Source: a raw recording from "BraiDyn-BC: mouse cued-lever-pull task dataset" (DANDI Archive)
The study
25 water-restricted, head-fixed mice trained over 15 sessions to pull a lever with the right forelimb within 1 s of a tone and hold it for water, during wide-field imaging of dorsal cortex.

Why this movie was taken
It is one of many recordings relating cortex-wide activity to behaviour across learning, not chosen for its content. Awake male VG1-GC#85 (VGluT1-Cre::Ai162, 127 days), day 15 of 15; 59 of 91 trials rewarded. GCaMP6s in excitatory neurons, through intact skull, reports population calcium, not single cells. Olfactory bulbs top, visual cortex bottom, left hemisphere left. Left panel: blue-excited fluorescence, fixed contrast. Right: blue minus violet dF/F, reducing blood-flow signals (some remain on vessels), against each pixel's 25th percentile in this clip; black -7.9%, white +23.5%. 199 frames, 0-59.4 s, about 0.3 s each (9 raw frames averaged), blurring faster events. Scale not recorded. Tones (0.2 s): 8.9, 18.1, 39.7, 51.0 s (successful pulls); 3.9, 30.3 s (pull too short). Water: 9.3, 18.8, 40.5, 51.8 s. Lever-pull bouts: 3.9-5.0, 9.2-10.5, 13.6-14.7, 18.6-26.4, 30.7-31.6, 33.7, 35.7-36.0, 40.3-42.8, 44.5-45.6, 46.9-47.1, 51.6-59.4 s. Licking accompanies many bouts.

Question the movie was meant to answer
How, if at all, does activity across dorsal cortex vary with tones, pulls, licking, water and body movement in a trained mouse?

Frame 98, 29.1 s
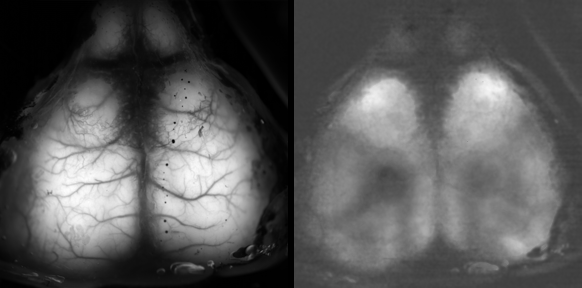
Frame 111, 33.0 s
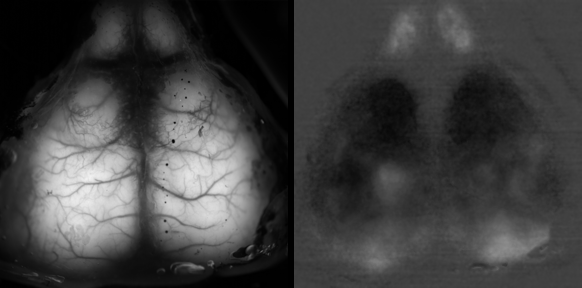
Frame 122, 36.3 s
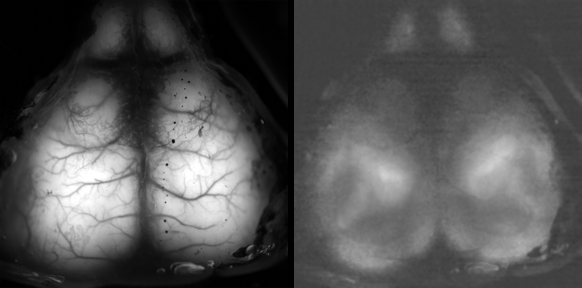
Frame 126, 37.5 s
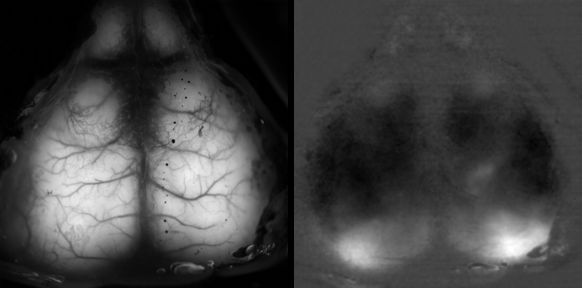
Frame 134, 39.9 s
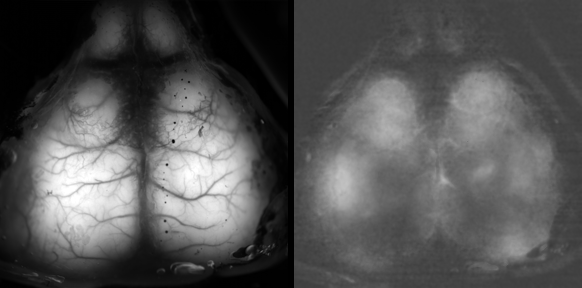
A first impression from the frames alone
A focal limb patch outlives two successive lulls and switches hemisphere, while its mirror site is dark. Seen: a compact left patch stands out at 33.0-35.4 s, with its mirror site on the right dark by about 35.1-35.4 s. After the next movement (36.3 s, both sides active) a narrow oblique right patch survives at 37.2-39.9 s, and the left mirror site is a focal trough at 39.0 s. Callosal and shared inputs normally match the hemispheres, so an alternating one-sided residue is unusual. Inference: the patch may report which contralateral limb is loaded or held during stillness, set by the previous movement. The dark mirror could reflect interhemispheric inhibition or simply an unloaded limb. The right patch lies close to a surface vessel, so residual blood signal must be excluded.

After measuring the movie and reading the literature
Medial limb cortex goes one-sided, then switches
Once in a one-minute clip, a small patch of a mouse's cortex that probably represents a hind leg was relatively active on the left for a few seconds and then on the right; unequal use of the two legs is the likeliest cause, but the legs were not recorded.

The first reader noticed that medial limb cortex, probably the hindlimb area by position, was active on one side and later on the other. What was seen is real, but the switch happened once. Across six movies, 1 of 65 pairs of successive quiet periods shows opposite strong imbalance, and time-shifting this clip produces one or more in 55% of shifts. No rule follows from it.

Within the clip, a compact left patch stands above its surround from about 32.4 to 36.0 s while the matching right site is weak. After a movement that activates both sides, a right streak stands out until about 40 s and the left becomes a local trough. Folded at the midline, the two centres agree within about 2 pixels. Contrast far exceeds frame noise. Blue fluorescence alone shows both, as does the signal with global activity removed, and the streak lies between vessels. Violet subtraction enlarges the effect without creating it. Averaging and baseline choice cannot switch sides, but one minute was excerpted from thirty.

Parts of the description fail. The patch does not simply outlive movement: left activity collapses, re-ignites near a lever pull at 33.7 s, collapses, and returns as licking begins. Quiet periods are not special; in 4 of 5 other movies imbalance is commoner in active frames. The dark mirror gives no evidence of inhibition: right darkness at 34.8 s is cortex-wide, and mirror sites are positively correlated after symmetric activity is removed, though weak suppression would escape this test.

One-sided events passing all three checks occur in 3 of 5 other movies, from 2 of the 4 mice; 11 of 23 candidate runs pass overall, 3 of 6 here. The claim extends no further.

The likeliest cause, inferred, is unequal use of the hindlimbs. Body load rises with imbalance in all five other movies, but not in this clip (-0.26), which counts against movement for these events. Neither movement nor held load can be tested: hindlimbs were not filmed and load was not measured per paw.

The passages read in the source paper do not report this. The nearest work opened, PMC7179949, decodes paw position from wide-field somatosensory signals; forelimb proprioceptive cells (PMC10097678) and posture tuning in hindlimb cortex (PMC10319800) make such imbalance expected. What is left as new is the description of a single side switch. It is mainly a reminder that hindlimb posture goes unmeasured in such tasks.

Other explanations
1. Held or loaded limb (first reader's version): about 20%, counted within the 65%. For: contrast lasts about 3.6 s left and 2-3 s right; load is not higher during imbalance in this clip (-0.26). Against: absolute signal collapses and re-ignites; not lull-specific; no side switch between lulls in 54 pairs elsewhere.
2. Decoupling of the hemispheres without a limb cause: about 15%. For: residual L-R correlation here is low, +0.10, against control pairs' median 0.49 (10th percentile 0.11). Untestable here.
3. Interhemispheric inhibition: about 10%. Against: residual correlations are positive in all six movies (+0.10 to +0.63), and the left trough at 39.6 s (-4.3) resembles that at 1.5 s on both sides. But the test is weak: injected suppression of 0.25 moves the main value only from 0.10 to -0.06, and 0.5 leaves +0.50 in the day-7 movie. Suppression is not excluded.
4. Blood-flow or vessel residue: about 5%. Blue alone shows both patches and the streak lies between vessels. Against this dismissal: implied violet is anticorrelated with the L-R signal (-0.65 here), so subtraction enlarges the effect (left 6.8 corrected vs 4.6 blue).
5. Indicator decay or unequal gain: about 5%. Left drops 16.7 to 2.1 in 0.9 s, then rises; both main events survive gain removal, though 12 of 23 candidate runs overall fail at least one of the two checks.

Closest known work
NEAREST: PMC7179949 (opened, passages): wide-field calcium imaging in head-fixed mice; paw position is decoded well from primary somatosensory cortex, proprioception suggested; an SVD component joins left lower-limb and right upper-limb areas. Same: side-specific limb cortex linked to paws. Left as new here: only the description of one seconds-long switch of medial-limb imbalance.
PMC10097678 (opened, passages): passive forelimb displacement; fS1 cells mostly phasic, occasionally tonic while the limb is held. Same: a mechanism that could give movement or held-limb signals. Differs: forelimb, imposed movement, tonic result in single cells.
PMC10319800 (opened, passages): rat S1 hindlimb and trunk neurons tuned to back posture and movement; hindlimbs suggested as untracked drivers. Differs: freely moving, spikes, hemispheres not compared.
PMC10986998 (opened, passages): forelimb and hindlimb S1 contribute most to behaviour classification; laterality attributed to individual differences. Differs: no event-level side switching.
PMC8253780 (opened, passages): barrel cortices decorrelate during whisking as callosal activity falls. Differs: whisker cortex, no focal switch.

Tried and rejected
- Lull-to-lull switching as a rule: rejected, 1 of 65 pairs, time-shift P=0.55.
- Lull specificity and strict alternation: rejected.
- Vessel, image motion, duplicates, saturation: rejected.
- Global gain difference: rejected for the two main events; 12 of 23 candidate runs in six movies fail this or the blue-only check.
- My earlier count of 4 of 5 repeating movies: narrowed to 3 of 5 after blue-only and gain checks.
- Inhibition: no support, but the test is insensitive to weak suppression.
- Processing: 9-frame averaging blurs time but is equal on both sides and cannot make a focal side switch. The 25th-percentile baseline can shift a site's level but not switch its side within a clip. Violet subtraction enlarges the contrast; blue alone retains both events. Dorsal projection mixes depth and scattered light and cannot separate hindlimb S1 from overlapping motor cortex. One minute of a 30-minute session was seen, so the switch may be a chance pick.
- Limits: sites in other mice were placed by eye from asymmetry hot spots, which favours finding asymmetry; violet is reconstructed from 8-bit panels.

